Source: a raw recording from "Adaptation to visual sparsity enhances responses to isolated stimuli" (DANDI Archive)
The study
The authors image genetically targeted neurons of the motion-vision pathways in the optic lobe of living, head-fixed flies by two-photon microscopy while light and dark patterns are shown. They ask how these neurons adapt to stimulus sparsity, that is, whether contrast changes are rare and isolated or dense.

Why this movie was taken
It is one recording of many, across several ON- and OFF-pathway cell types, and was not chosen for what it shows. Mi1 neurons (ON-pathway medulla cells; metadata: UASGC6f, R19F01) of a 2-7-day-old female express GCaMP6f, brighter when calcium rises. Top: fluorescence, background-subtracted. Bottom: change from each pixel's median in this clip (grey none, white brighter, black dimmer). One optic-lobe plane; one minute starting 9.6 min into a 15 min recording; 195 frames, each averaging 4 raw frames, about 0.31 s apart at the stated 13 frames/s (the file also carries a conflicting rate of 3), so faster changes are blurred. Stimulus identity and times, scale and orientation are not recorded. Speckle is photon noise; faint stripes may be stray stimulus light; paired black and white edges may be tissue motion. We corrected no motion or bleaching.

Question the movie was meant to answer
Does calcium in Mi1 neurons change during visual stimulation, and if so where, when and in which direction?

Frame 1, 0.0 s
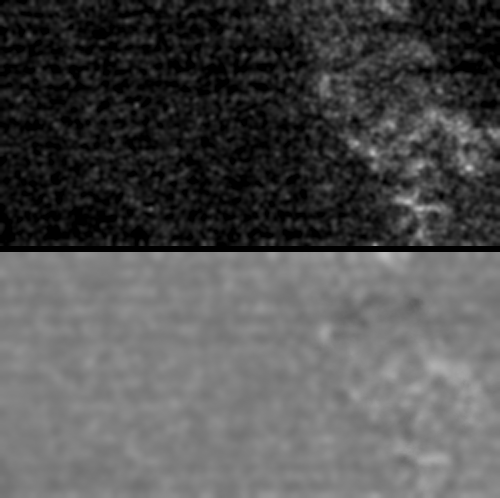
Mi1 neurons carry the ON signal of fly motion vision, with roughly one cell per medulla column, each viewing one point in space. In other work, the lamina cell L1 releases glutamate in the dark, and Mi1's response to brightening needs glutamate-gated chloride channels. The sign change is shared among several synapses, however: GABA receptors contribute, and Mi1 still responds when it alone lacks the glutamate channel (PMC6845231). Brightening relieves this inhibition, so Mi1 depolarises, calcium enters through voltage-gated channels, and its terminals in deep medulla release acetylcholine onto T4 motion detectors. Here GCaMP6f reports that calcium, and the study asks whether the responses rescale when contrast changes are rare or dense.

At this moment the Mi1 neurites hold modest, uneven calcium. A mesh of small bright varicosities, probably arbors of neighbouring columns cut by the plane, fills one part of the optic lobe, with an arbor patch on one side of it and a branched neurite on the other. The layer cannot be assigned, and the large dark area shows little labelled Mi1 membrane. Part of the mesh and the branched neurite sit slightly above their clip median, which suggests mildly raised calcium, while part of the arbor patch is below. Brightness also reflects how much indicator and membrane each spot contains, so one frame cannot show whether a visual response is under way.

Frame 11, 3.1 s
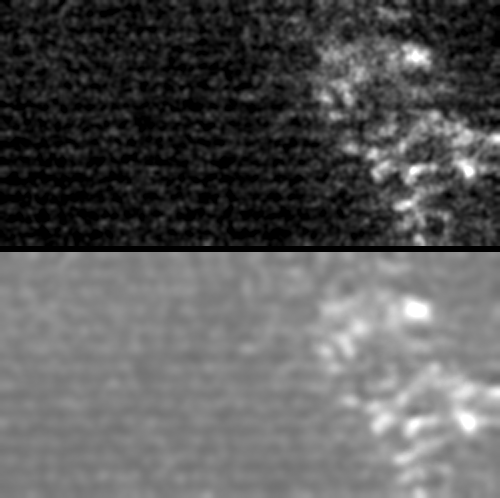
Calcium is now rising in many Mi1 neurites at once, after sagging below its median at 1.5 s. The mesh and the neighbouring arbor patch brighten together at 2.2 s, the mesh slightly more, and the branched neurite joins at 2.5 s. The mesh pulls ahead at 2.5 s, but by 3.1 s the arbor has caught up: both are roughly 80 to 90% above their median, and one arbor varicosity is among the brightest. The gain is nearly all positive, without matching dim patches, so sideways tissue motion cannot explain most of it. Some reshaping of the neurites means a small shift may contribute.

Brightening in the columns' visual fields would probably do this, by relieving Mi1 of glutamate-driven inhibition. The nearly shared onset suggests that light reached many columns together, with only modest differences in how strongly each was driven. GCaMP6f can rise within a few hundred milliseconds, so a climb lasting about a second suggests sustained or repeated drive rather than one brief flash. Without stimulus times, spontaneous or state-dependent activity remains possible.

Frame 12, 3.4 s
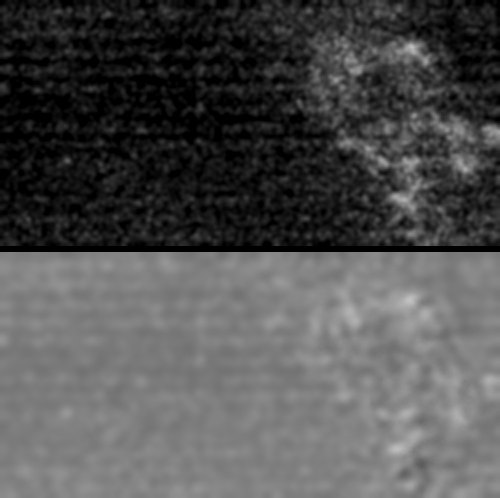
The Mi1 signal falls back toward its median within one 0.31 s step: the labelled neurites together lose about a third of their fluorescence. Mesh, arbor patch and branched neurite all dim, so calcium has probably fallen in many columns at once. If light dimmed over them, L1 would release more glutamate, Mi1 would hyperpolarise, calcium channels would close, and extrusion and buffering would clear the rest; GCaMP6f can lose much of its signal in a few hundred milliseconds. All three regions stay modestly above median, so some elevation remains.

The brain also moved. Recognisable varicosities shift in the same direction and their outlines smear within the averaged frame, more than the weaker signal alone would cause. Sideways movement relocates fluorescence rather than removing it, so it cannot account for a loss shared by all regions. A change of depth could add to the fall, although in dense neuropil it would usually swap some neurites for others rather than dim them all.

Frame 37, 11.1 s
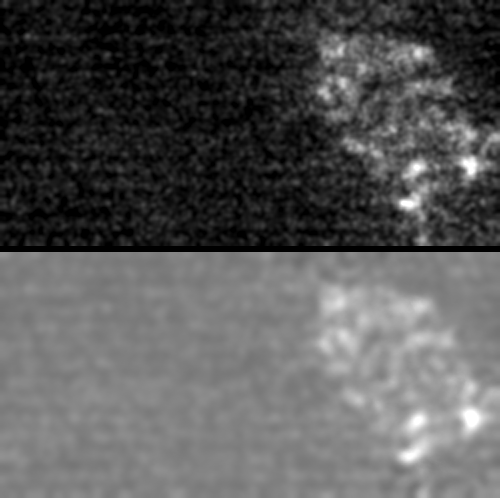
Mi1 neurites go through a run of calcium bouts rather than one drop and one long rise. The signal rebounds strongly across all regions at 3.7 s, dips to or below median at 4.3 to 4.6 s, and jumps again at 4.9 s. After another dip at 5.5 s the branched neurite and mesh lead a slower recovery, and from 6.2 s the labelled neurites stay above median on average through 11.1 s, with crests at 6.8, 8.3 to 8.6 and 11.1 s that are about as high as the earlier one at 3.1 s. In other work a steady light step gives Mi1 a transient rise that settles to a plateau within 2 s (PMC6845231), so repeated crests on a raised floor probably mean repeated light in these columns' visual fields; arousal could also contribute.

Between 9.2 and 10.5 s the signal splits. Three large varicosities hold nearly double their median brightness while the arbor's interior and the fine branches fall and varicosities at the mesh's outer edge drop below it; all but the fine branches recover strongly by 10.8 s. Different columns losing and regaining drive could do this. The pattern of fine neurites also changes somewhat then, so a small depth shift is a serious rival for this episode.

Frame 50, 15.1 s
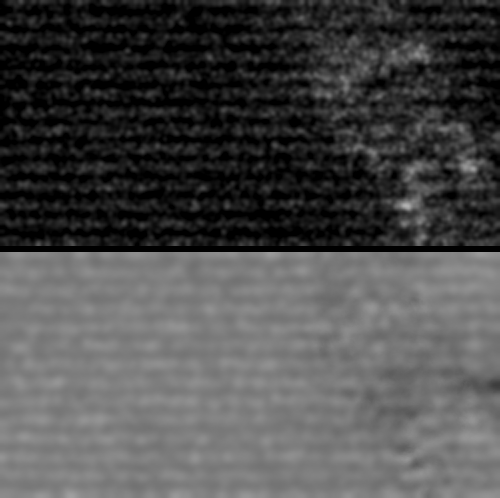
Mi1 calcium climbs to its highest level so far, then collapses. The signal rises in steps through 12.0 and 12.6 s to a crest at 13.2 s, when the arbor patch reaches about 2.7 times its median brightness, the branched neurite more than twice and the mesh about 1.7 times. The arbor's far-rim spot is strongest, at about three times its median from 12.6 to 13.2 s. The arbor's interior takes part in this crest, though it dips at 12.3 s. By 13.5 s the central mesh has already returned to its median while the arbor and branched neurite stay high.

The signal then drops at 13.8 s, partly recovers at 14.2 to 14.5 s and is at or below median everywhere by 15.1 s. This repeated rise and fall fits separate bouts of calcium entry riding on a sustained elevation, perhaps as light and dark alternate over these columns. The last fall takes about 0.6 s, which suits channel closure and calcium clearance with GCaMP6f. The rim and neurite varicosities keep their places throughout, so displacement explains little.

Stripes strengthen as the signal falls. If they are stray stimulus light, simple brightening over these columns would not be expected to lower Mi1 calcium; surround inhibition or light falling elsewhere could reconcile this, but the stimulus is unknown.

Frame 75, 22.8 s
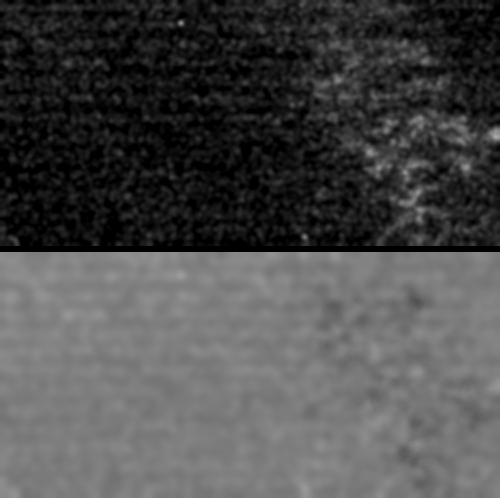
Mi1 neurites enter a long quiet spell broken by two small bouts of calcium. From 15.4 to 18.5 s the labelled neurites lie well below their median, at 17.2 s by about half. Taken together over this spell, the varicosities and the fork keep the shapes and places they had when bright, so the fall is mainly a loss of calcium signal rather than of focus; single frames look dissolved because so little light is left. Because the median includes active periods, this low may be resting calcium rather than active inhibition.

A first bout, at 18.8 to 19.1 s, is strong in the branched neurite and a nearby large varicosity but barely lifts the mesh and arbor patch above median. All three regions are low again by 19.4 s. A second, weaker bout at 20.3 to 20.6 s reaches the branched neurite and the mesh's outer edge while the arbor stays below median. Everything is low from 20.9 to 22.2 s and only partly back by 22.8 s.

The unequal gains probably reflect columns receiving different amounts of light. The brain shifts slightly around 21.5 s, so details of that low are less secure.

Stripes accompany the high signal at 19.1 s, so my earlier link between stripes and falling calcium does not hold consistently.

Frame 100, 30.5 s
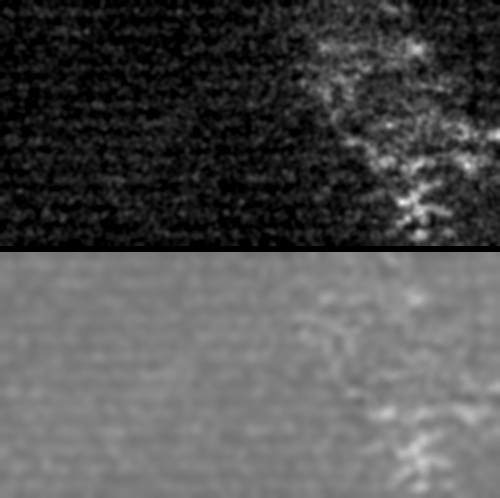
Mi1 neurites pass through several modest bouts, roughly 1 to 3 s apart, so the signal keeps cycling irregularly. The arbor patch, especially its rim, is prominent at 23.1 s. At 24.3 s the mesh takes over, about 50% above median. At 24.9 s the branched neurite and mesh dip first while the arbor stays slightly raised; the arbor then falls at 25.2 s as one large varicosity at the mesh's edge flares. Mesh and branched neurite rise again at 25.8 s. Nearly everything sinks to about half its median by 28.0 s, then all three regions recover briefly at 28.3 to 28.6 s, fall at 29.2 to 29.8 s and rise once more by 30.5 s, the branched neurite strongest.

The changing leader probably reflects columns driven by different amounts at different times, with inhibition returning between bouts. The brain also moves, visibly at 24.6 to 25.2 s and most clearly at 29.8 s, when the whole pattern is displaced, so regional differences in those frames say little about calcium. The rises at 28.3 and 30.5 s are nearly all positive and shared by all regions, as expected of calcium entry.

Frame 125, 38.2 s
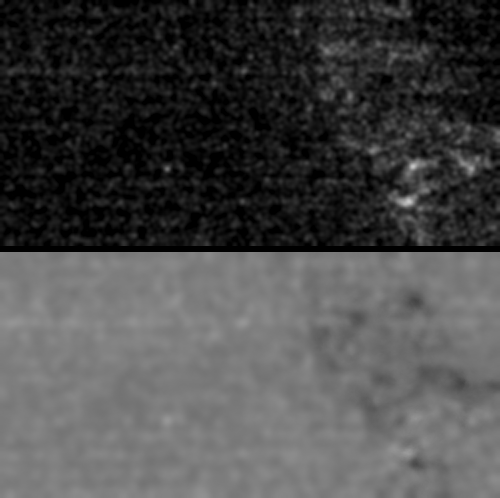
Mi1 neurites run through another dip and a rebound lasting nearly 2 s, then a string of shorter bouts. The bout at 30.8 s is followed by a low at 31.7 to 32.3 s. All three regions climb again at 32.6 to 32.9 s and stay raised to 34.5 s, peaking at 33.5 s with arbor patch and branched neurite about 70% above median, and the branched neurite recovers nearly the same shape. Calcium clearance and renewed entry could each occur in about a second, probably as inhibition returns and lifts. Stripes are strong at 32.9 s, but they remain an uncertain sign of stimulus light.

The signal sinks to about median at 35.1 s, recovers at 35.4 s, drops at 36.0 to 36.3 s and recovers again at 36.6 s, when the mesh gains most and the branched neurite little. From 37.2 s all three regions fall, and by 37.8 to 38.2 s arbor and mesh are 40 to 50% below median. A few varicosities near the branched neurite come back to about their median at 38.2 s, ahead of the rest. Separately driven columns could explain this, as could some movement during the low at 37.5 s; the pattern at 38.2 s itself shows no clear loss of focus beyond what the weak signal would produce.

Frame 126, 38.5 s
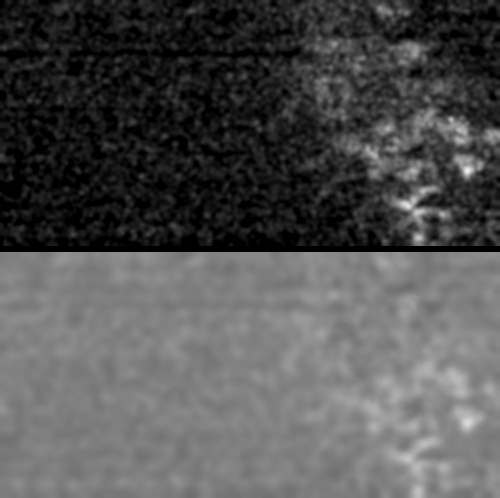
Calcium probably rises quickly across all three Mi1 regions, because total fluorescence of the labelled neurites doubles within one 0.31 s step. Mesh and arbor patch each more than double, the mesh reaching well above its median and the arbor slightly above, and the branched neurite goes from below to clearly above median. Light relieving inhibition over many columns at once would do this, and GCaMP6f can brighten this fast.

The branched neurite again shows its forked branches, where at 38.2 s only compact varicosities stood out. The varicosities had already recovered while the branches were still dim, so the fork may have reappeared simply as its branches filled with calcium-bound indicator. A slight change of depth could add to this, but refocusing alone would be expected to trade some neurites for others, not double the light from all of them. The fly's own movement or arousal could also raise Mi1 activity, and nothing here reports either.

The regional split at 38.2 s was therefore brief, a difference of one or two frames in when separate neurites recovered.

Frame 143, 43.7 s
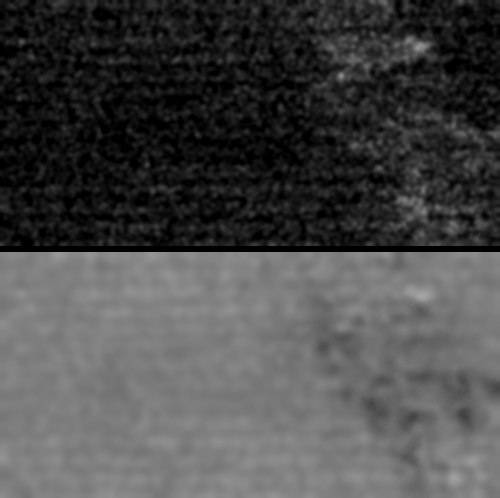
Two Mi1 bouts involve most regions, and then the arbor patch lights up alone. The branched neurite and two large varicosities nearby peak at 39.4 s with the arbor mildly raised; at 40.0 to 40.3 s the arbor is low while the branched neurite stays slightly above median. At 40.6 to 40.9 s a stronger bout raises all three regions by half or more above median, probably a calcium rise shared by many columns. It fades by 41.2 to 41.5 s, and by 41.8 s nearly all labelled neurites are low.

At 42.8 s two spots on the arbor's far rim brighten while the mesh stays below median. They peak at 43.1 s, when the brightest rim spot is about 2.5 times its median, remain raised at 43.4 s and are back near median by 43.7 s, when the rest of the arbor and the mesh are at their lowest.

This reverses the usual ranking, so the arbor is not simply a weaker follower. Calcium entering a few separately driven columns would produce it: the rim rises and decays over about a second, in its usual place, while the mesh and branched neurite change little. The branched neurite looks diffuse meanwhile, so a small tilt cannot be excluded, but it would not readily make one rim flare and fade.

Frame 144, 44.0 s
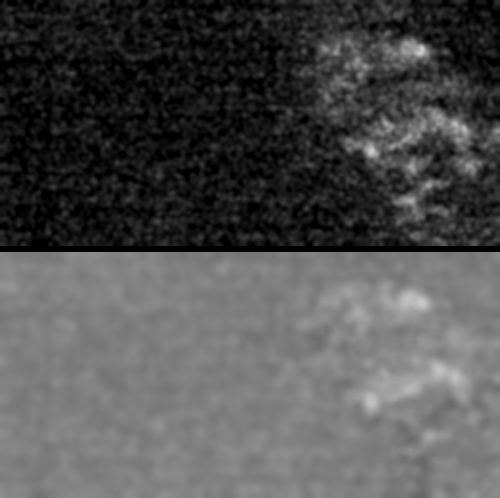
Calcium probably re-enters Mi1 neurites in a new bout: total signal doubles within one 0.31 s step. The mesh goes from well below to clearly above its median, led by a large varicosity at its edge and the stretch of neurite opposite, and the arbor patch rises with it. The branched neurite regains its fork but stays near or just below its median, so it gains little calcium here.

The arbor's far-rim spot, which had just faded after its solitary flare, brightens a second time together with the mesh. Its first flare therefore looks like a separate local event rather than the leading edge of this one. Light relieving inhibition over both sets of columns at once would explain the shared rise, and the weak branched neurite suggests that its column received less. A depth shift would be expected to trade regions against one another, so it is a poor explanation for mesh and rim rising together. Stray-light stripes weaken during this rise, so they still do not track the signal consistently.

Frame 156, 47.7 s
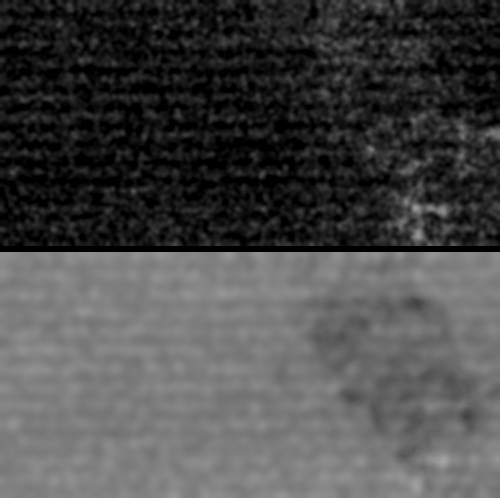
Mi1 neurites lose their raised signal, stay low for about two seconds, flare once, and fall low again. Mesh and arbor patch are highest at 44.3 s; by 44.6 s the mesh has eased to its median while the arbor is still raised, and by 44.9 to 45.2 s all three regions are low, roughly 40 to 45% below median. The broad loss with few matching gains fits calcium clearance after channel closure, probably as inhibition returns.

At 46.8 s all three regions brighten for one frame: mesh and arbor by about 40% above median, the branched neurite by more, and varicosities at the mesh's outer edge to more than twice theirs. The brain is displaced at the same moment, more than in most frames, and bright neurites may have been carried in from beyond the field's edge. A gain shared by the arbor patch, far from that edge, still suggests that some calcium entered, but its size cannot be trusted. At 47.1 s only the branched neurite remains raised, still displaced, and by 47.7 s mesh and arbor are less than half their median brightness.

Stripes are strongest at 46.8 and 47.1 s, across a rise and a fall, so they remain a poor guide to drive.

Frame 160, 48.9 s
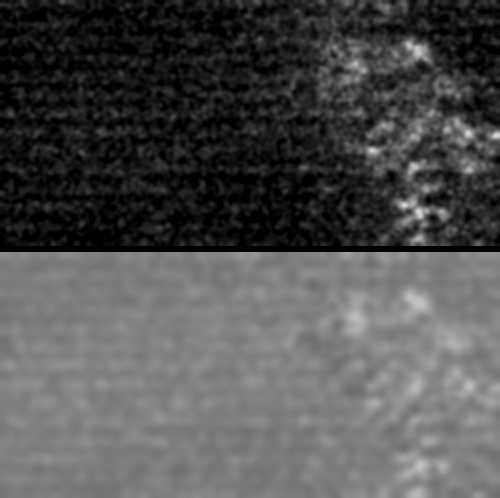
Mi1 neurites end a low of about a second and a half with an abrupt rise in all three regions, probably renewed calcium entry as brightening lifts inhibition. The signal stays low through 48.3 s, when each frame holds so little light that even the branched neurite looks diffuse; taken together, the low frames still show its fork and the mesh varicosities, though less faithfully than photon noise alone would predict. The mesh begins to recover at 48.6 s, slightly ahead of the arbor patch. One 0.31 s step later total signal is up by about 70%: the arbor's far rim and a second interior spot are clearly raised, and mesh and branched neurite are modestly above median.

The mesh's lead is only one frame and small, so it says little about columns being driven in a fixed order. The nearly all-positive gain across separate regions argues against sideways motion. The neurites look sharper as they brighten largely because more light defines them; some movement during the low may add to the contrast, but a depth change alone would not be expected to raise all three regions together.

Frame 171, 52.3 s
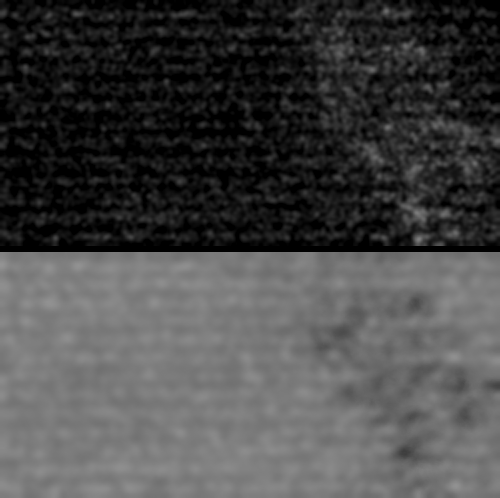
Mi1 neurites go through one more low, high, low cycle, and this one offers good evidence for local calcium entry. The rise at 48.9 s is brief: all three regions are low by 49.5 s and stay so at 50.2 s. At 50.5 s the varicosities at the mesh's outer edge are already well above median while mesh and branched neurite are only just there and the arbor patch is still below. At 50.8 s all three regions rise together, by about 40 to 60% above median, with the edge varicosities far ahead. After an easing at 51.1 s, mesh and branched neurite are high again at 51.4 s. The edge varicosity still shines at 51.7 s as the arbor returns to its median, and everything is low at 52.3 s.

The fork looks similar at 48.9 and 51.1 s, yet the edge varicosity is far brighter at 51.1 s, so general focus explains its gain poorly. Its column was probably driven earlier and more strongly, although, being cut by the field's edge, it could have moved into view.

The brain shifts a little through this bout, so movement may alter individual varicosities, but the shared rise and fall fit calcium entry and clearance. Stripes are strong at both a low and a high, so they remain uninformative.

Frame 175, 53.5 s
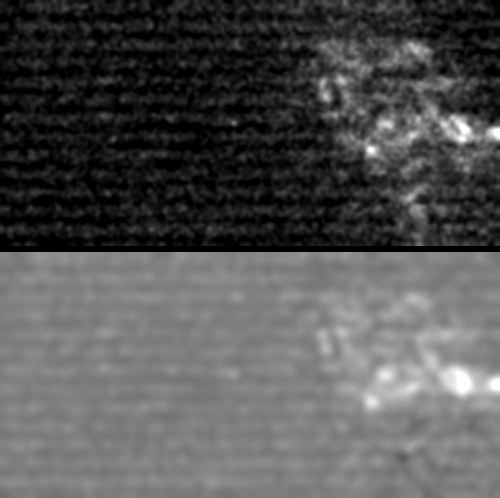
Calcium is probably rising first in Mi1 varicosities at the mesh's outer edge, in the second bout there within about three seconds. After the general low, this edge brightens weakly at 52.6 s and is above median by 52.9 s, while the arbor patch and branched neurite remain low. By 53.2 s the arbor is near median, and in the next 0.31 s step the mesh and arbor rise together to about 50% above it, with two large edge varicosities strongest at more than twice their median. Light may have relieved inhibition of that column first or most strongly.

The early gain lies beside a dark patch, so a tissue shift may have contributed to the lead. The branched neurite regains some outline while staying near or below median, with small paired edges. This unequal, nearly all-positive gain supports local calcium entry over uniform refocusing, though a tilt could still favour the mesh.

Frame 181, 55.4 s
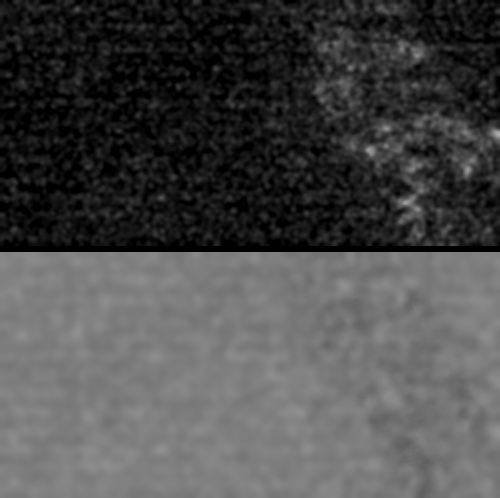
The Mi1 calcium signal passes from the mesh to the arbor patch, then collapses everywhere. At 53.8 s both are strongly raised, the mesh slightly more, and the two large mesh-edge varicosities have begun to ease. Both dip at 54.2 s. At 54.5 s the arbor becomes strongest, about twice its median, led by its far-rim spot at about two and a half times. By 54.8 s that spot still shines and the branched neurite's fork is raised, while the central mesh has eased to near its median. This handover probably reflects calcium entering columns driven at different times. The rim spot keeps nearly its place, which argues against sideways displacement, but a fine oblique process stands out briefly beside the arbor at 54.2 s, so depth may also have changed a little.

The arbor is only modestly raised at 55.1 s, and all regions are below median by 55.4 s, fast enough for channel closure and calcium clearance with GCaMP6f. The dim branched neurite keeps a recognisable fork and the mesh its pattern, so this loss is hard to blame on defocus.

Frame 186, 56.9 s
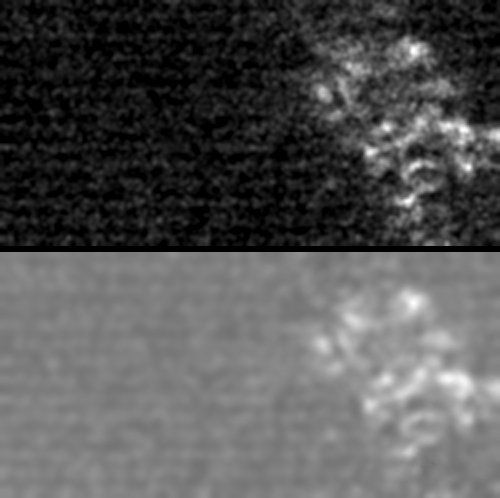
Calcium probably re-enters Mi1 neurites across both mesh and arbor patch, in one of the broadest rises so far. The low first deepens: mesh and branched neurite dim further from 55.7 s, and by 56.0 to 56.3 s all regions are at their faintest, mostly 30 to 50% below median. The varicosities look diffuse there only because little light remains; taken together these frames keep the pattern seen when bright. Mesh and arbor recover together, weakly and with small paired edges at 56.6 s, then strongly in the next 0.31 s step, reaching roughly two and a half to three times their 56.3 s brightness.

Many varicosities, including the arbor's rim spot and those at the mesh edge, occupy nearly the same places at 55.4 and 56.9 s but are far brighter now. This supports calcium entry strongly over refocusing. Shared brightening could lift inhibition over many columns together, though arousal could also act broadly.

The branched neurite gains less, mainly near the mesh, with its farther branch near median, so its column may have been driven more weakly.

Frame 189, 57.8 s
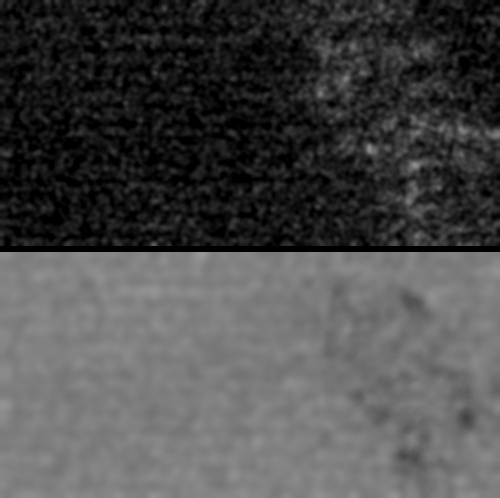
The broad Mi1 elevation lasts only briefly, and calcium probably clears over the next 0.9 s as glutamate-driven inhibition returns and calcium channels close. Mesh and arbor patch both weaken at 57.2 s but stay mostly above median, with the arbor's far-rim spot still raised. This shared, stepwise decline suits GCaMP6f decay across many columns.

At 57.5 s paired bright and dark edges run through all three regions, mostly in the same direction, so the brain shifted and local differences there say little about calcium. One mesh-edge varicosity flares while its neighbours fade. Its column may have received another burst of entry, but because the field's edge cuts it, movement into view is equally plausible.

By 57.8 s, with the brain back in place, nearly all neurites are about a third below median, including the rim spot and the branched neurite. The fork is hard to see in so little light. The low need not mean calcium below rest, because the median includes active periods.

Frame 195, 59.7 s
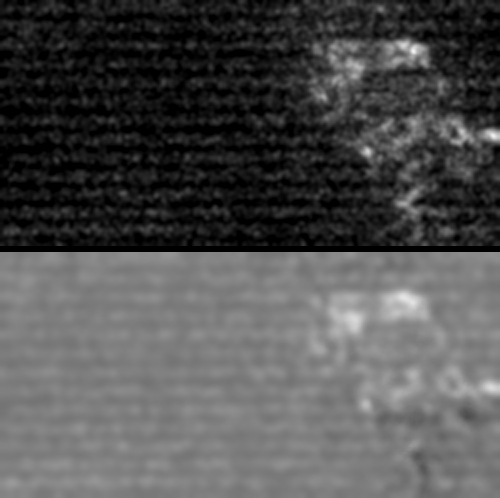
Calcium probably re-enters Mi1 neurites in one last bout, with the mesh leading the arbor patch and the balance then shifting toward the arbor. All regions are low at 58.2 s. The central mesh brightens at 58.5 s while the arbor is still below median, the arbor's far-rim spot follows at 58.8 s, and both are strong by 59.1 s. After easing at 59.4 s, the arbor gains more broadly by 59.7 s as the central mesh weakens. Differently timed light over these columns could lift L1's inhibition in this order.

The branched neurite stays mostly at or below median, even with its fork visible at 59.7 s, which argues against uniform refocusing. Yet dark patches beside the mesh and its changing outline show movement. The mesh-edge varicosity jumps from dim to bright in one step and, cut by the field's edge, may simply have moved into view.

The clip thus supports recurring Mi1 calcium rises and falls, but cannot tie them to the stimulus.

